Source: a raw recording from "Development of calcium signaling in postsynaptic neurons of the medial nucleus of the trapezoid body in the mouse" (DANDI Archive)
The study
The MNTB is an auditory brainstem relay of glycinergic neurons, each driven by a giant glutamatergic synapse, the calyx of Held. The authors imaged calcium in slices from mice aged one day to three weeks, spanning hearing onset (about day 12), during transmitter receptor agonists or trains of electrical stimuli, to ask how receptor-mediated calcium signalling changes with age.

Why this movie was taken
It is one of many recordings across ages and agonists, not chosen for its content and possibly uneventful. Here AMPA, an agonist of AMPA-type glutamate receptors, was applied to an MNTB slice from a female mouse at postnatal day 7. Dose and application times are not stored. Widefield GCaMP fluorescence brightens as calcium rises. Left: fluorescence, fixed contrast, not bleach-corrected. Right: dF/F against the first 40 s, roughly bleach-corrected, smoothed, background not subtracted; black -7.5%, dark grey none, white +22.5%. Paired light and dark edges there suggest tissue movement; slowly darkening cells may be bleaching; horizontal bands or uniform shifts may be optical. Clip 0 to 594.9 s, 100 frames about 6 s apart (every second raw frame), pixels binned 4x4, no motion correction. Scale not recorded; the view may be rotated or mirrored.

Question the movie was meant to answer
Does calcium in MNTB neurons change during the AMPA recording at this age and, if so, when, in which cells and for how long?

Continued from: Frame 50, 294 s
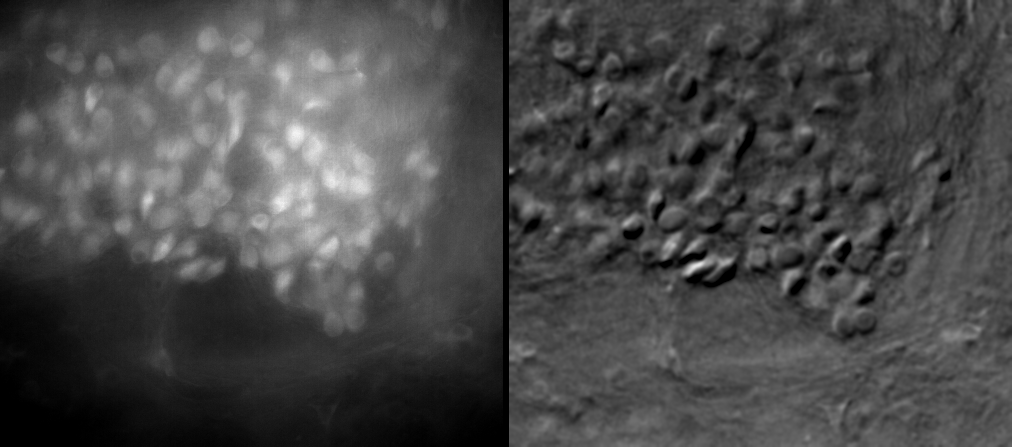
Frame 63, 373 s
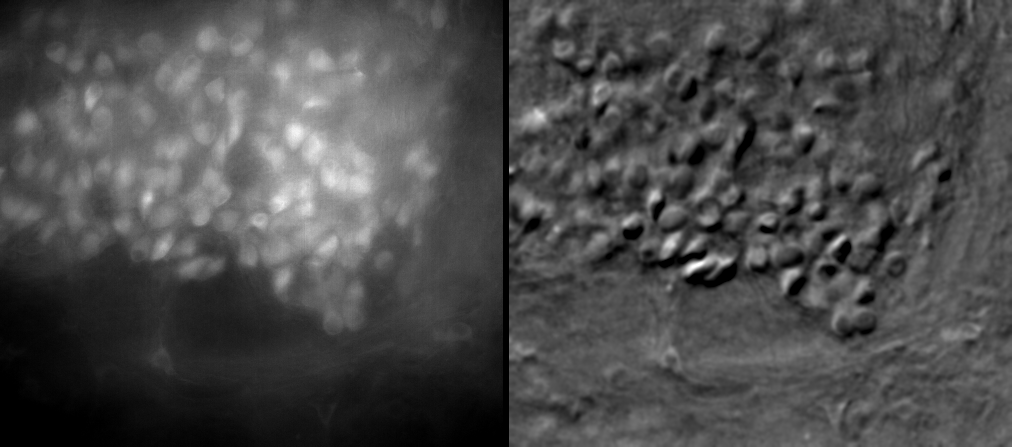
A second round of calcium rises passes through the MNTB, this time cell by cell. Between 300 and 373 s about eight scattered somata brighten in turn. The border soma that began to lighten just before peaks first, near 318 s, followed by cells deeper in the cluster near 325-343 s, and by others at about 360-373 s. Most rise over roughly 20-40 s and several are already fading. The changes are about 1-3% of local fluorescence, abrupt in a few cells only and not mirrored by dark edges, so calcium entry fits better than displacement, although one or two that stay raised may partly reflect focus.

The clearest in dF/F lies at the end of the cluster farthest from the angular cell. It also took a small part in the response at 144 s, now climbs from about 331 s and levels off at 361-373 s.

Unlike the event at 144 s, these onsets are spread over more than a minute and leave the tissue outside the nucleus quiet. Slow depolarisation, release from internal stores, delayed excitability after AMPA or stress could each act cell by cell; a weak second exposure is not excluded. Two of the cells are near neighbours that peak about 24 s apart, but the overall order shows no clear travelling wave. The angular cell shows no renewed rise.

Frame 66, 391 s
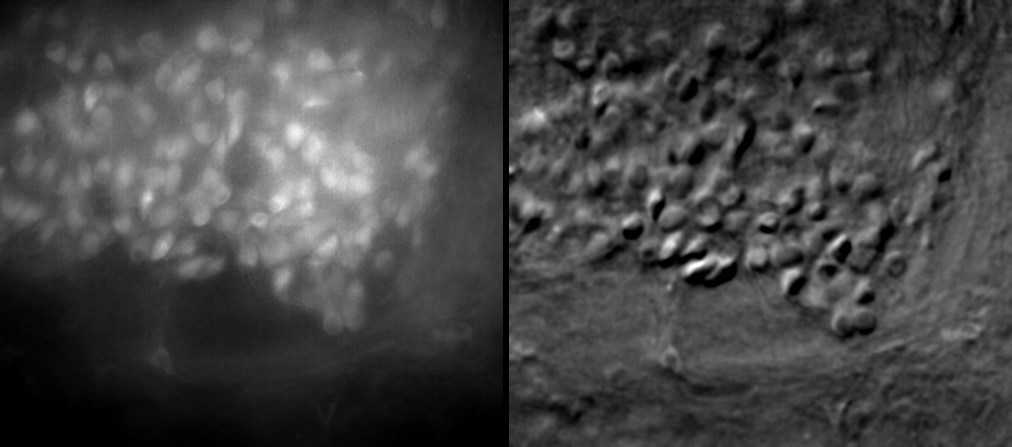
The second round of MNTB calcium rises is now mostly declining, while two further somata begin to brighten. The cell at the end of the cluster is past its peak and has lost about an eighth of its gain by 391 s. A soma that peaked near 367 s and others from earlier in the round fade as well, which fits pumps and exchangers overtaking entry at different times in different cells.

On the side of the nucleus away from the sharp border, two separate somata creep up from about 379-391 s. Their rises are still small, and one lies where the light band at 391 s could distort it, so they are only probable. If they grow, recruitment is still continuing a minute and a half after the round began, which would favour slow, cell-by-cell excitation over one shared stimulus.

The darkening at 391 s, strongest toward two opposite sides of the field, crosses unrelated tissue and is another light change. The slice keeps creeping at about its usual rate, so paired edges still need discounting. The angular cell outside the nucleus has almost merged with its surroundings, with no renewed calcium entry.

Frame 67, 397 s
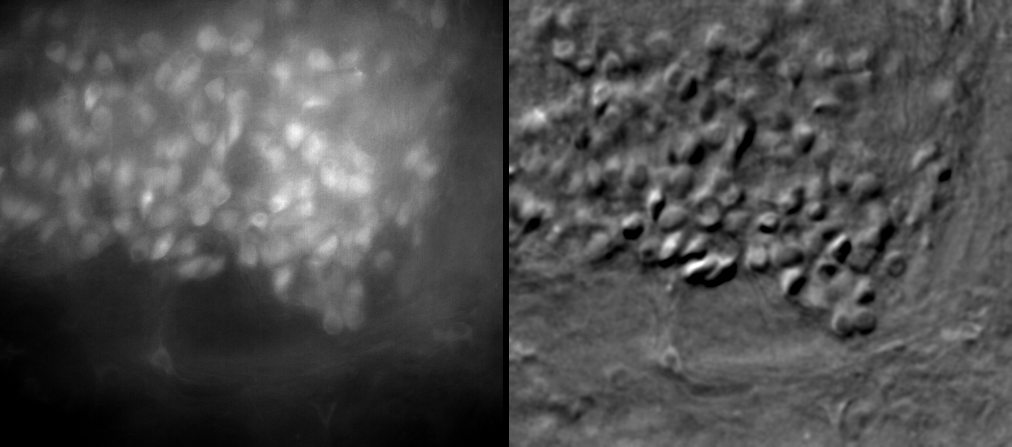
Two more MNTB somata show a calcium rise. Both lie on the side of the nucleus away from its sharp border, had begun to creep up by 391 s, and step up further by 397 s. Part of the step in one of them could be the light returning there, but the other lies deeper in the cluster, where the light band is weaker. Late, separate onsets like these fit individual cells reaching threshold more than a fresh, common stimulus.

The sparse tissue lightens again in dF/F by 397 s, and the far side of the nucleus follows. As at 288-294 s, a smooth dip and recovery within seconds across unrelated cells fits changing light, not calcium being cleared and readmitted everywhere.

The neuron, or tight group, at the end of the cluster is slowly losing its raised signal, now nearly a fifth below its peak, so clearance has begun to exceed entry there. One isolated soma just outside the cluster has a dark ring with a paler margin around most of it. Slight swelling or defocus could cause that, but it is unchanged and does not indicate a calcium rise. The angular cell's faint residual contrast is not renewed.

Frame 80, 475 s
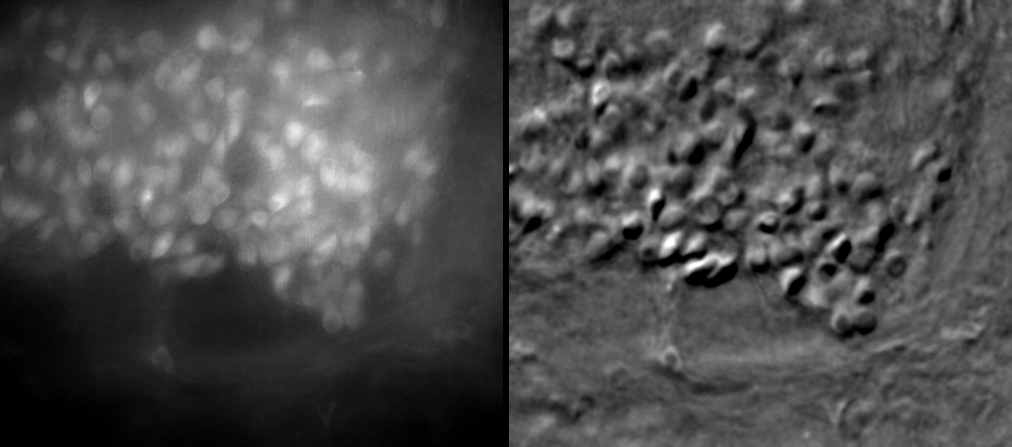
The MNTB's second round of calcium rises is ending, with a few late recruits. The soft patch at the end of the cluster fades steadily, to half its gain by about 415 s, and is barely distinguishable by 463-475 s. Its rise and recovery span nearly two and a half minutes, a slow, self-limited load cleared by pumps and exchangers, and recovery argues against irreversible calcium overload in a dying cell. Several other somata that rose earlier decline over similar times, so slow clearance is a shared property of this round, unlike the 12-18 s transients at 144-162 s.

The two somata that stepped up at 397 s peak within about 12 s and then fade slowly. New single-cell rises appear at about 427-445 s in a dim patch near the sharp border, at 433-451 s in a cell beside one of those two, and at 451 s in the dense part of the cluster. The first holds its level without decay, so a cell coming into focus could imitate calcium there.

Whether AMPA, spontaneous activity or a local glial event starts these episodes remains open. Deeper in the cluster, one rimmed soma becomes slightly paler over a persistent dark edge, which movement can explain. The angular cell's residual signal is not renewed.

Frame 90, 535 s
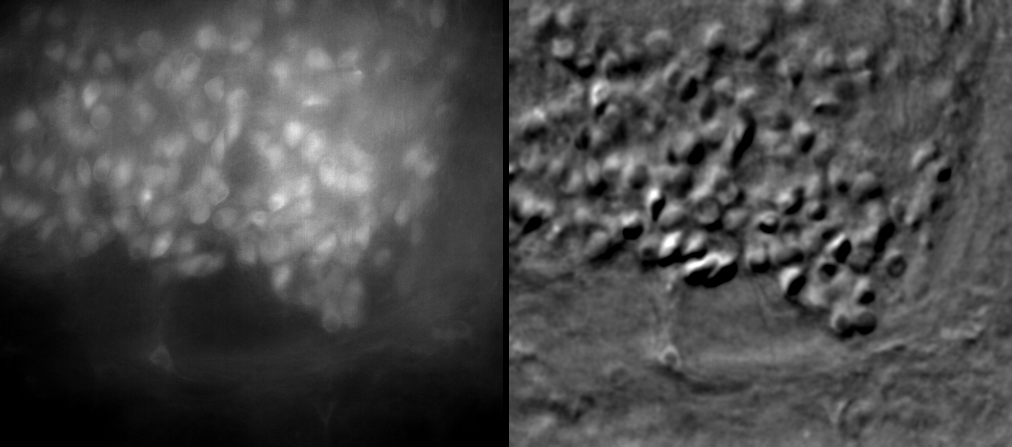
The MNTB neurons show no new calcium response through 535 s. The neuron, or tight group, at the end of the cluster does not rise again, and several somata from the second round continue their slow decline towards rest. Small changes in some pale somata deeper in the cluster are no larger than frame-to-frame flicker. This quiet minute indicates that recruitment of new cells has stopped for now.

The border somata keep strong one-sided edges because the slice is still creeping, though somewhat more slowly than before; the change in a single minute is too small to see in one cell. Continuous drift in one direction favours mechanical settling or perfusion flow. AMPA-driven swelling that relaxes with washout would tend to reverse, though the washout time is unknown.

Outside the nucleus, the angular cell's faint paleness no longer exceeds its surroundings measurably, so its calcium has returned to rest within the limits of this view. The outline still visible there, like those of the branching cells, is probably displacement and focus. A light band near 499 s dims two opposite sides of the field briefly and is not a calcium change.

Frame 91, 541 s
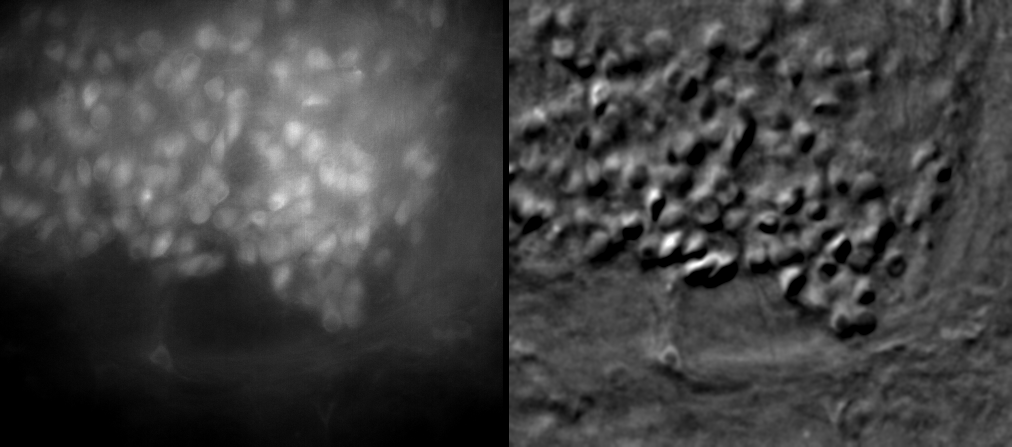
One MNTB soma begins a new brightening at 541 s, at the rim of the cluster near its narrow end and close to the isolated ringed cell. The cell rises while the tissue around it dims, in one 6 s step, so light cannot explain it. Calcium entry is likely, although one frame cannot separate it from a small focus shift.

At the same moment the whole field dims by roughly 2%, in the nucleus as well as in the sparse tissue. In the earlier bands the middle of the field was spared, but here it loses at least as much as the edges. Labelled cells and cell-poor tissue fall together within about 6 s, so a drop in illumination is more likely than calcium clearance.

The other somata keep the same one-sided edges, as slow slice creep continues, and none shows a matching rise. The angular and branching cells gain no contrast. If AMPA is still present, it is not driving a shared calcium load in these principal neurons; a lone late riser fits the scattered, cell-by-cell events seen since about 300 s.

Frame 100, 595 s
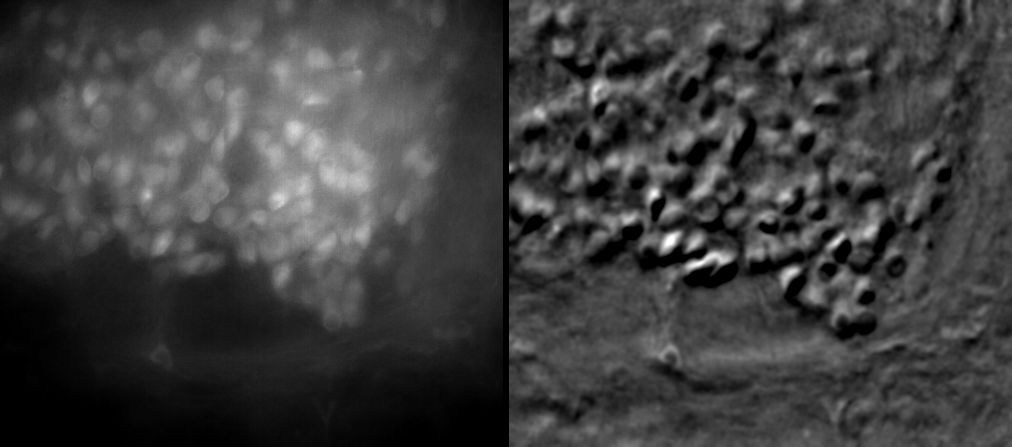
The soma at the rim of the cluster that brightened at 541 s climbs until about 570 s and then holds to the end, without decaying. A sustained calcium load in one cell is possible, but so is a lasting focus change. No other MNTB neuron responds. Dark edges beneath some border somata deepen and join up by 595 s, which fits slice creep; over the whole recording it amounts to about a third of a soma diameter.

Across the movie, MNTB calcium changes were small and confined to a minority of cells. About ten soma-sized spots rose together at 144-150 s, mostly for 12-18 s, as cells and fibres outside the nucleus responded more strongly and for minutes. A second, staggered round of about eight cells followed between about 300 and 373 s, with a few single late events. One cell fired about every 30-40 s from the start until roughly 355 s.

The first event is probably the AMPA response, since other AMPA recordings in this dataset begin rising at about 150-170 s, but the application is not recorded here. A low dose, light from out-of-focus cells, or slice damage could explain why most somata stayed quiet; in neonatal cortical slices, neurons filled with GCaMP did not join evoked activity (PMC11232372).

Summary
MNTB principal neurons are glycinergic relay cells normally driven by the calyx of Held. Bath AMPA should depolarise them directly, admitting calcium through voltage-gated channels and any calcium-permeable AMPA receptors, until pumps, exchangers and buffers restore rest. Here most principal neurons showed no detectable rise, but a minority did. Before any shared event, one soma-sized spot fired rhythmically every 30-40 s and another rose once at 78-84 s.

At 138 s an angular cell outside the nucleus brightened, and by 144 s calcium rose across the slice. At least eight soma-sized spots within the nucleus brightened together, about ten by 150 s, mostly for 12-18 s. Cells and fibre-like strands in the sparse tissue rose more strongly, by about 8-10%, and decayed over one to several minutes. A second round followed: about eight somata rose in turn between about 300 and 373 s, two more near 397 s and a few later, mostly decaying over one to two minutes or more. Throughout, the slice crept by about a third of a soma diameter in all, giving growing one-sided edges. Dips strongest at two sides of the field were light changes.

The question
Yes, calcium changed, but weakly and in a minority of cells. The best candidate for the AMPA response is the shared onset at 138-150 s: about ten spots in the nucleus, most back near rest by 162-168 s, and cells outside it that were still raised at 198 s and nearly at rest by about 400 s. Its timing matches other AMPA recordings in this dataset, including one from the same animal, which begin to rise at about 150-170 s. The application time is not stored, so the assignment is probable, not certain. The later rises, from about 282 s, were staggered and confined to single somata; the cell at the end of the cluster rose from about 331 s, peaked at 361-373 s and recovered by 463-475 s. These cannot be tied to AMPA. Local changes were only about 1-3% of total fluorescence, without background subtraction, so real calcium changes may be larger and smaller ones hidden.

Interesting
First, the shared event was brief in nuclear somata but long outside. The outer cells could be glia or other neurons; some glia elsewhere take up calcium through AMPA receptors (PMC6788192). Confidence is high that calcium rose and moderate that AMPA caused it, low on cell type. Cell-type markers, timed application, an AMPA receptor blocker and tetrodotoxin would help. Damaged cells may explain some of the silent somata: in neonatal cortical slices, GCaMP-filled neurons did not join evoked activity (PMC11232372). A viability dye would test this.

Second, the later round spread over more than a minute without a clear travelling order. Delayed excitability, store release, stress or a weak second exposure are possible. Confidence is good that most of these were calcium rises and low on mechanism. Store depletion, calcium channel block and a vehicle control would separate them.

Third, one cell fired about every 30-40 s from the first frame, through the shared event, until roughly 355 s. It could be a spontaneously active neuron or an oscillating glial cell. Faster imaging with tetrodotoxin would distinguish these.

